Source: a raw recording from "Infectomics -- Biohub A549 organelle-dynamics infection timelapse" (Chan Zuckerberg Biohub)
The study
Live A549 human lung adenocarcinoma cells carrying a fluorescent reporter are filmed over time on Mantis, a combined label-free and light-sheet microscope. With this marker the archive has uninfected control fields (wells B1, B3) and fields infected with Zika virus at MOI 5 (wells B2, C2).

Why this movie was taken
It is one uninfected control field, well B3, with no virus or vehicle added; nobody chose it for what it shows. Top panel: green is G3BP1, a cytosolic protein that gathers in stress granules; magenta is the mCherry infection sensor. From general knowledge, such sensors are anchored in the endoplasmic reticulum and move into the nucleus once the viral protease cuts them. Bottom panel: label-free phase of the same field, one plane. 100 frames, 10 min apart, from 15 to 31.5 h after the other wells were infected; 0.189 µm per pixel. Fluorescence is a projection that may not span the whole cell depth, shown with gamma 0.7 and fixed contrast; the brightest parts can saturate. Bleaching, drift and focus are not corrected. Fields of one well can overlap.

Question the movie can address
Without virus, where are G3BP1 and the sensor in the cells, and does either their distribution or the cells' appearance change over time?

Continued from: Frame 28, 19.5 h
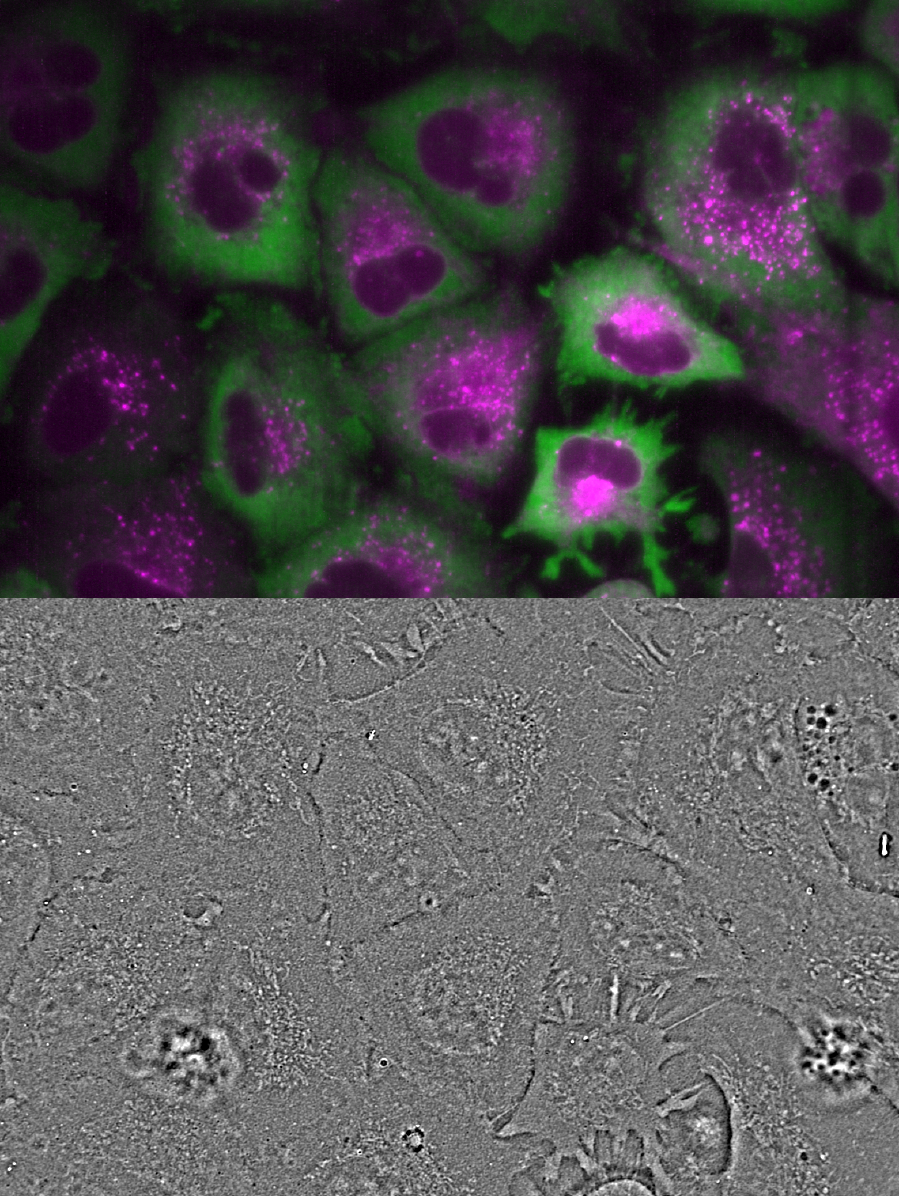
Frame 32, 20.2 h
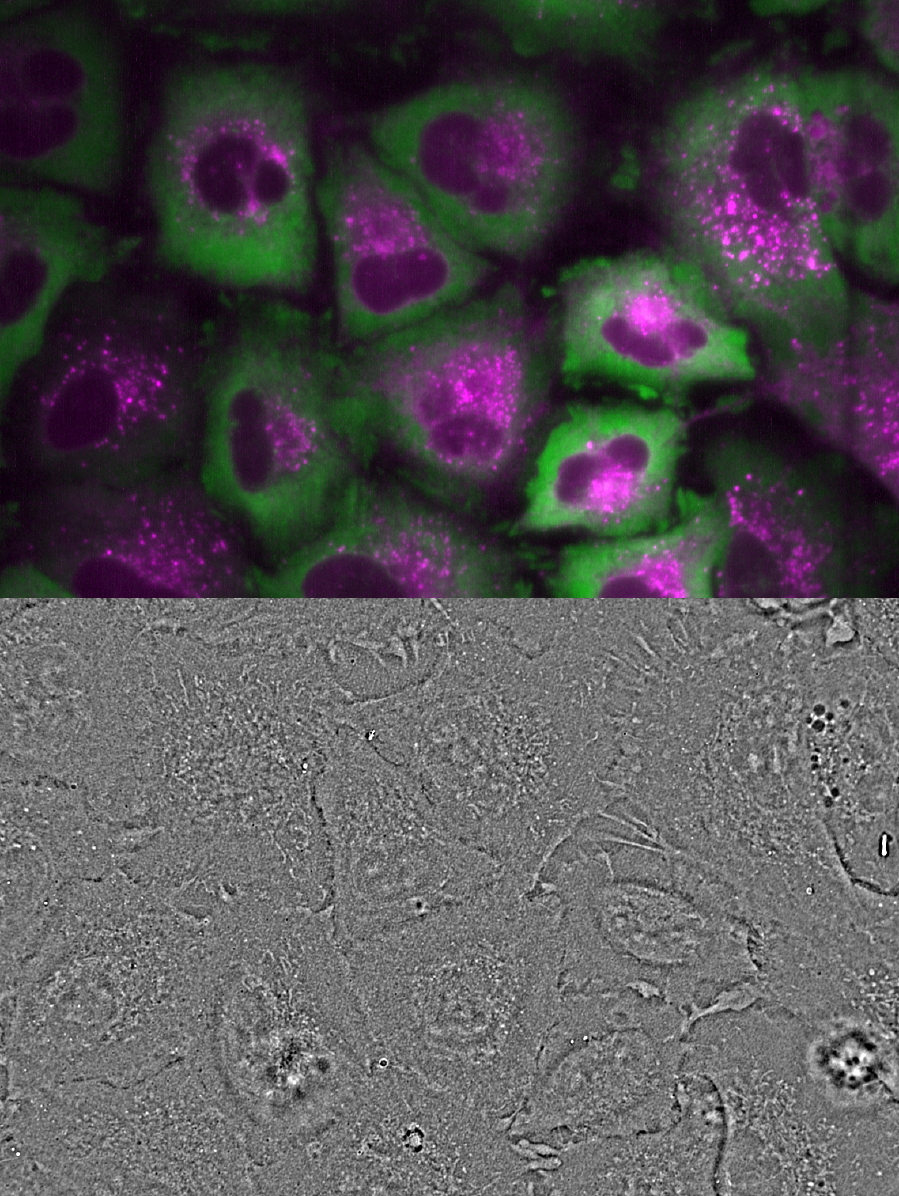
The lower neighbour has probably completed mitosis, with much of it still outside the field. Its smooth dome roughens and widens by 19.8 h, then flattens into a pointed, spread cell by 20.0 h. A nucleus excludes G3BP1, and the sensor puncta gather on the side facing the first pair of daughters. This repeats the earlier sequence of rounding and respreading, but neither its furrow nor its sister is visible, so division is inferred.

The first daughters continue settling into interphase. The lower one trades its fingers for a smoother, ruffled border, and both advance into the gap between them. Their nuclei stay lobed and exclude G3BP1, with nucleoli now distinct in phase. The lower daughter's tight sensor cluster loosens into separate puncta, probably as organelles spread outward again along interphase microtubules. The rod between the sisters still spans part of the gap at 19.8 h, shrinks to a short remnant at 20.0 h and is gone by 20.2 h, but whether that was abscission or the closing gap hiding it remains unresolved.

No cell shows stress granules or sensor-filled nuclei, so a probable second division also triggers neither reporter.

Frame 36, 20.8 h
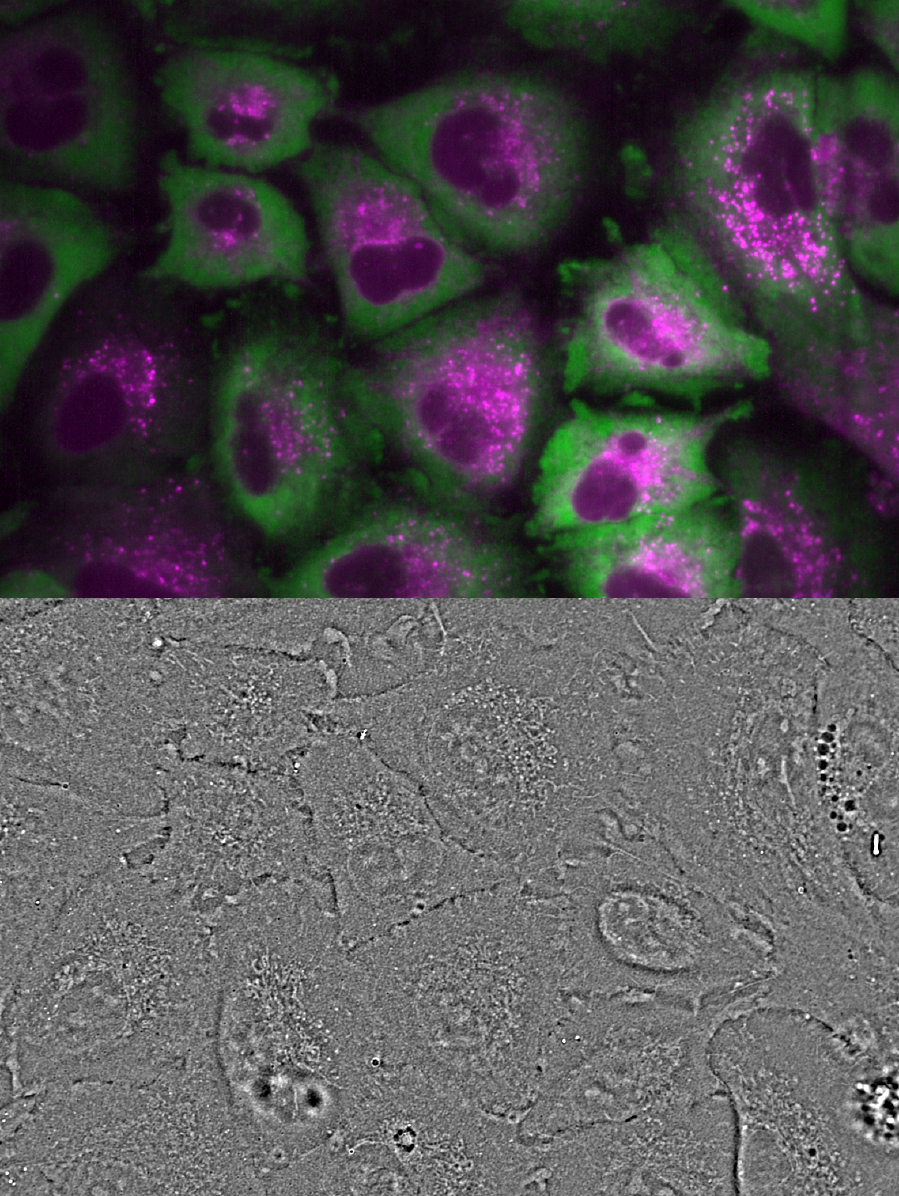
A second complete division occurs in the G3BP1-positive cell on the far side of the sheet from the first pair, and it follows the same course. The cell is spread, with a lobed nucleus, at 20.2 h. Within ten minutes it rounds to an oval tethered by radial fibres, and by 20.5 h it has contracted further. G3BP1 fills most of its centre but skips a narrow transverse bar, probably condensed chromosomes in a metaphase plate seen edge-on, while sensor puncta surround this region. By 20.7 h two blebbing daughters lie on either side of the bar's former position, as expected if the spindle ran perpendicular to it. By 20.8 h they are spread, with nuclei excluding G3BP1 again. The puncta sit mostly on the sides away from the sister, supporting the centrosome reading.

The earlier daughters keep ruffling, and their sensor clusters loosen further, now in both. No cell forms visible stress granules or fills its nucleus with sensor, so this looks like a healthy, proliferating control.

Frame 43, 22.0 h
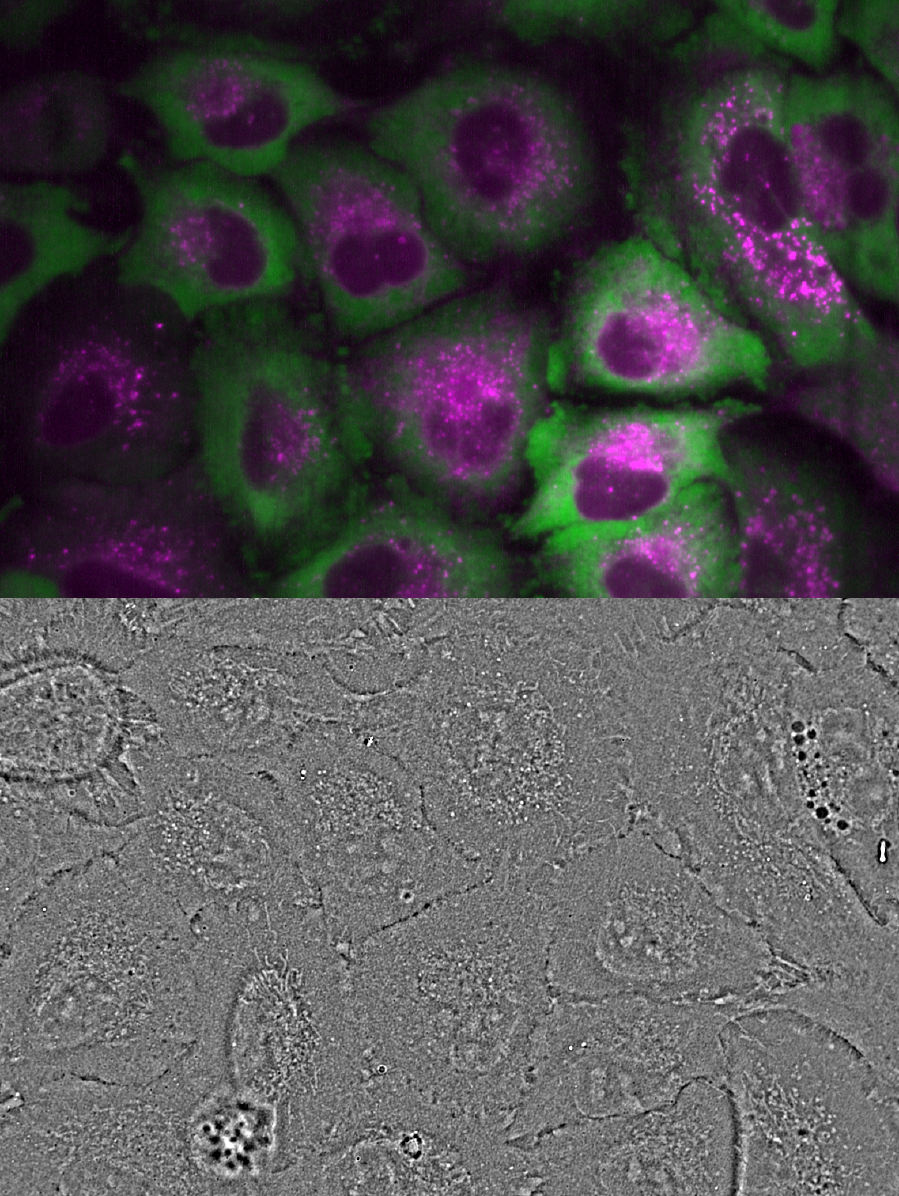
The second pair of daughters is returning to interphase shape while an edge neighbour probably enters mitosis. Those daughters smooth their borders and broaden and their nuclei enlarge, as expected during decondensation and regrowth. Their sensor puncta loosen, and the lower daughter's shift from the pole-facing side to its nucleus's flank. In the lower daughter of the first pair they pack between nucleus and sister, so organelles are not held at former pole positions, probably because centrosome or nucleus repositions.

The dim edge neighbour rounds between 21.7 and 21.8 h, with spikes resembling retraction fibres. Its fluorescence fades simultaneously, probably because it rises beyond the projected depth; death or detachment is possible.

Small G3BP1-free bodies beside both first daughters' nuclei disappear by 21.2 h in the lower and 22.0 h in the upper. They may be lobes merging or moving out of focus, though micronuclei or vacuoles cannot be excluded.

No granules or sensor-filled nuclei appear; isolated nuclear spots probably overlie nuclei.

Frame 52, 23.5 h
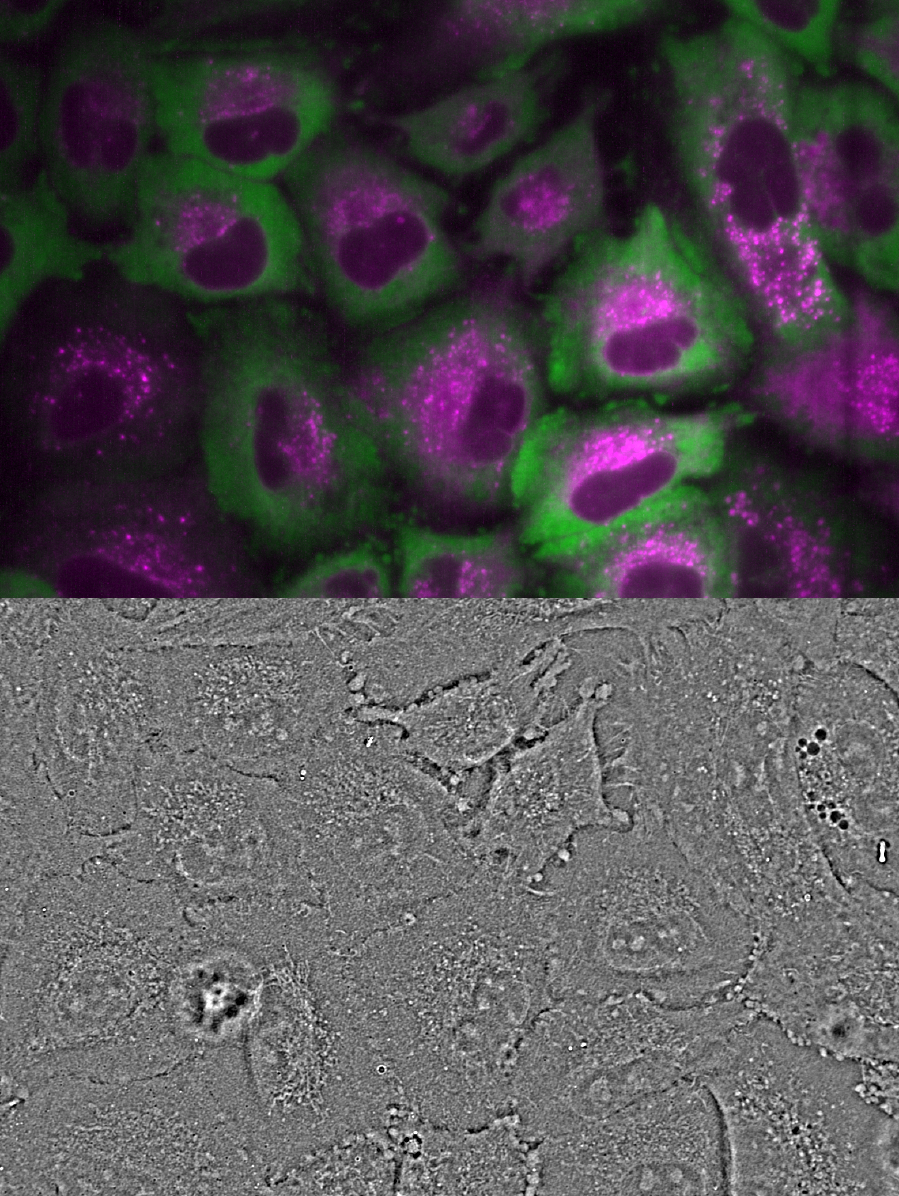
Mitosis sweeps through the neighbours. The G3BP1-dim cell at the top of the sheet stays spread until 22.8 h, when its nuclear outline already blurs, is round and fibre-tethered by 23.0 h, pinched into two lobes by 23.3 h and two pointed daughters by 23.5 h. In the lower daughter, sensor puncta crowd over the nuclear region, probably above or below the nucleus. The bottom-edge cell follows the same course and leaves two side-by-side daughters with blebbed borders.

The edge neighbour whose fate was uncertain reflattens from 22.3 h beside a new border that splits its footprint, and its dark nucleus returns, which argues against death and favours division.

The elongated, sensor-rich cell, mostly outside the field, pulls back at 22.3 h to a smooth curved edge trailing dense retraction fibres. From 22.8 h a ruffling sensor-rich, G3BP1-poor cell spreads over the same ground, and a second sensor-rich region shows below it by 23.5 h. They are probably its daughters, though neither its rounded body nor a furrow is in view.

In the first upper daughter, the sensor cluster moves to the side away from its sister as the nucleus lies crosswise. No granules appear, and no resolved nucleus fills with sensor.

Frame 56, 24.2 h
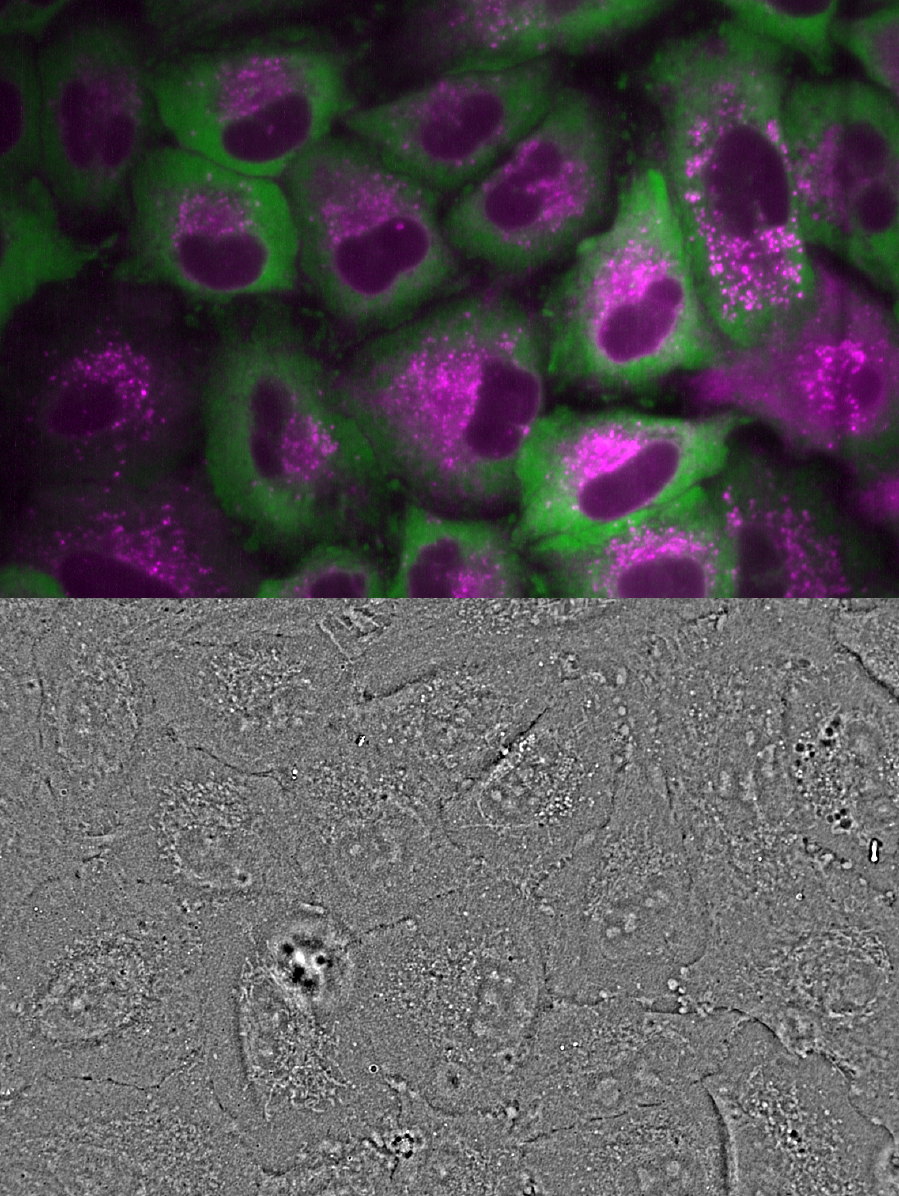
The G3BP1-dim daughters at the top of the sheet are completing mitotic exit. They lose their pointed outlines by 23.7 h, then broaden and close against their neighbours while their nuclei enlarge, consistent with re-adhesion and chromatin decondensation. Their G3BP1 brightens as they flatten, probably because more of each cell enters the projected depth rather than through new synthesis. The lower daughter's lobed nucleus now clearly excludes G3BP1, with puncta along its flank and cleft, supporting the view that they had overlain it. A straight phase-dark line between the sisters shortens, and may be their contact edge or a bridge remnant.

In the first pair, the upper daughter narrows and elongates away from its sister. Its nucleus tilts from crosswise, with the puncta staying beside it, so nucleus and organelles probably reorient together. The sensor-rich cell pushes a blunt protrusion towards the gap between those sisters. Its nucleus is now resolved and darker than its cytoplasmic sensor haze, arguing against nuclear filling there. No granules appear.

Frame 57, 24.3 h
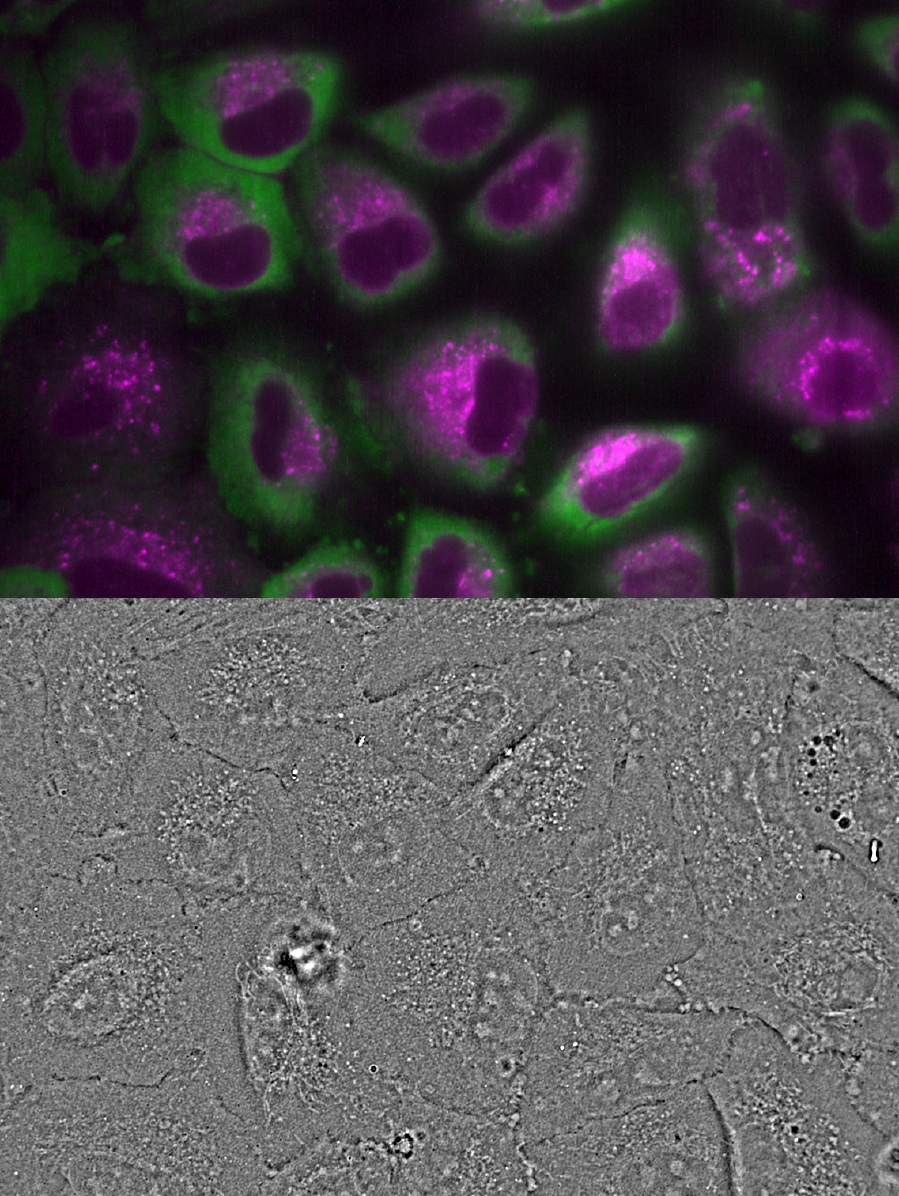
The sheet probably did not contract in these ten minutes. Cells on the right side seem to shrink to islands around their nuclei, but phase shows their borders still meeting, with no rounding or retraction fibres. The fluorescence has probably sampled a higher level there, since cells on the left keep their broad G3BP1-filled margins.

The loss therefore exposes cell architecture: thin lamellae drop out, while the thicker domes around nuclei, with their G3BP1 and sensor puncta, remain. The sensor-rich cell's protrusion disappears the same way, so withdrawal cannot be inferred. Its puncta now encircle the nucleus, suggesting that vesicles surround it at this level.

The upper daughter of the first pair has a hazier nuclear region with less contrast against the cytoplasm, probably from ER or vesicles above the nucleus. Without a comparable change in its neighbours, this is weak evidence for sensor entry. G3BP1 forms no visible granules, although the lost margins cannot be judged.

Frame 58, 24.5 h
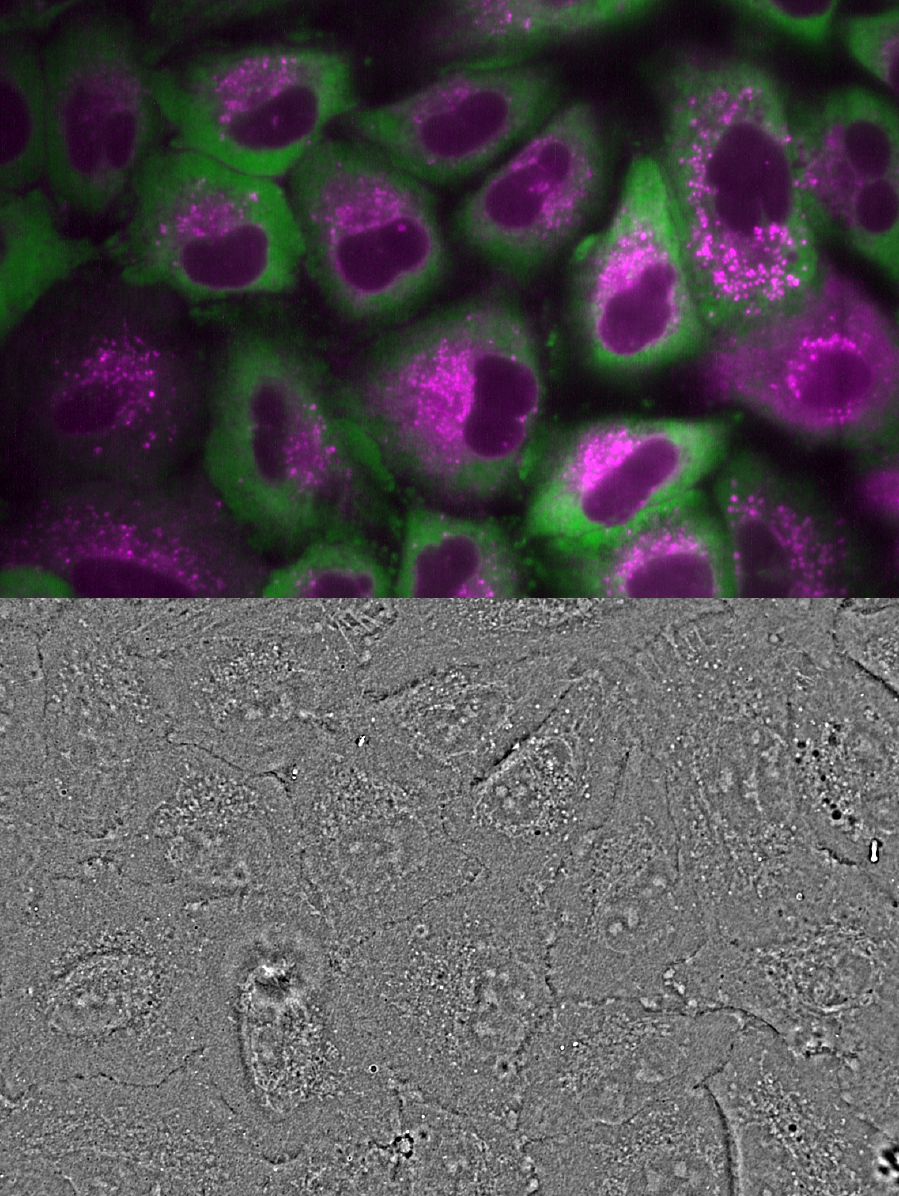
The sheet itself probably changed little; the fluorescence now samples a lower level again, and most of the cells' broad G3BP1-filled margins return together while their borders in phase barely move. The thinnest parts, such as the base of the first upper daughter beside the sister gap, are still missing, so the return is incomplete. That supports a sampling change, not contraction, at 24.3 h.

The upper daughter of the first pair now has a sharply bounded, evenly dim nucleus with sensor puncta capping its outer side, so its earlier haze was material above the nucleus and not sensor entry. The sensor-rich cell partly regains its protrusion toward the sister gap, with its nucleus still darker than the surrounding haze. Its tall neighbour shows many separate puncta packed below and around a cleft nucleus, which favours vesicles over continuous ER.

A cell near the edge shows two rounded G3BP1-free profiles, either deep lobes of one nucleus or two nuclei; one level cannot decide. The second sensor-rich patch, with little G3BP1, also returns at the edge, perhaps part of the sensor-rich cell's sister. The recovered margins contain no visible stress granules.

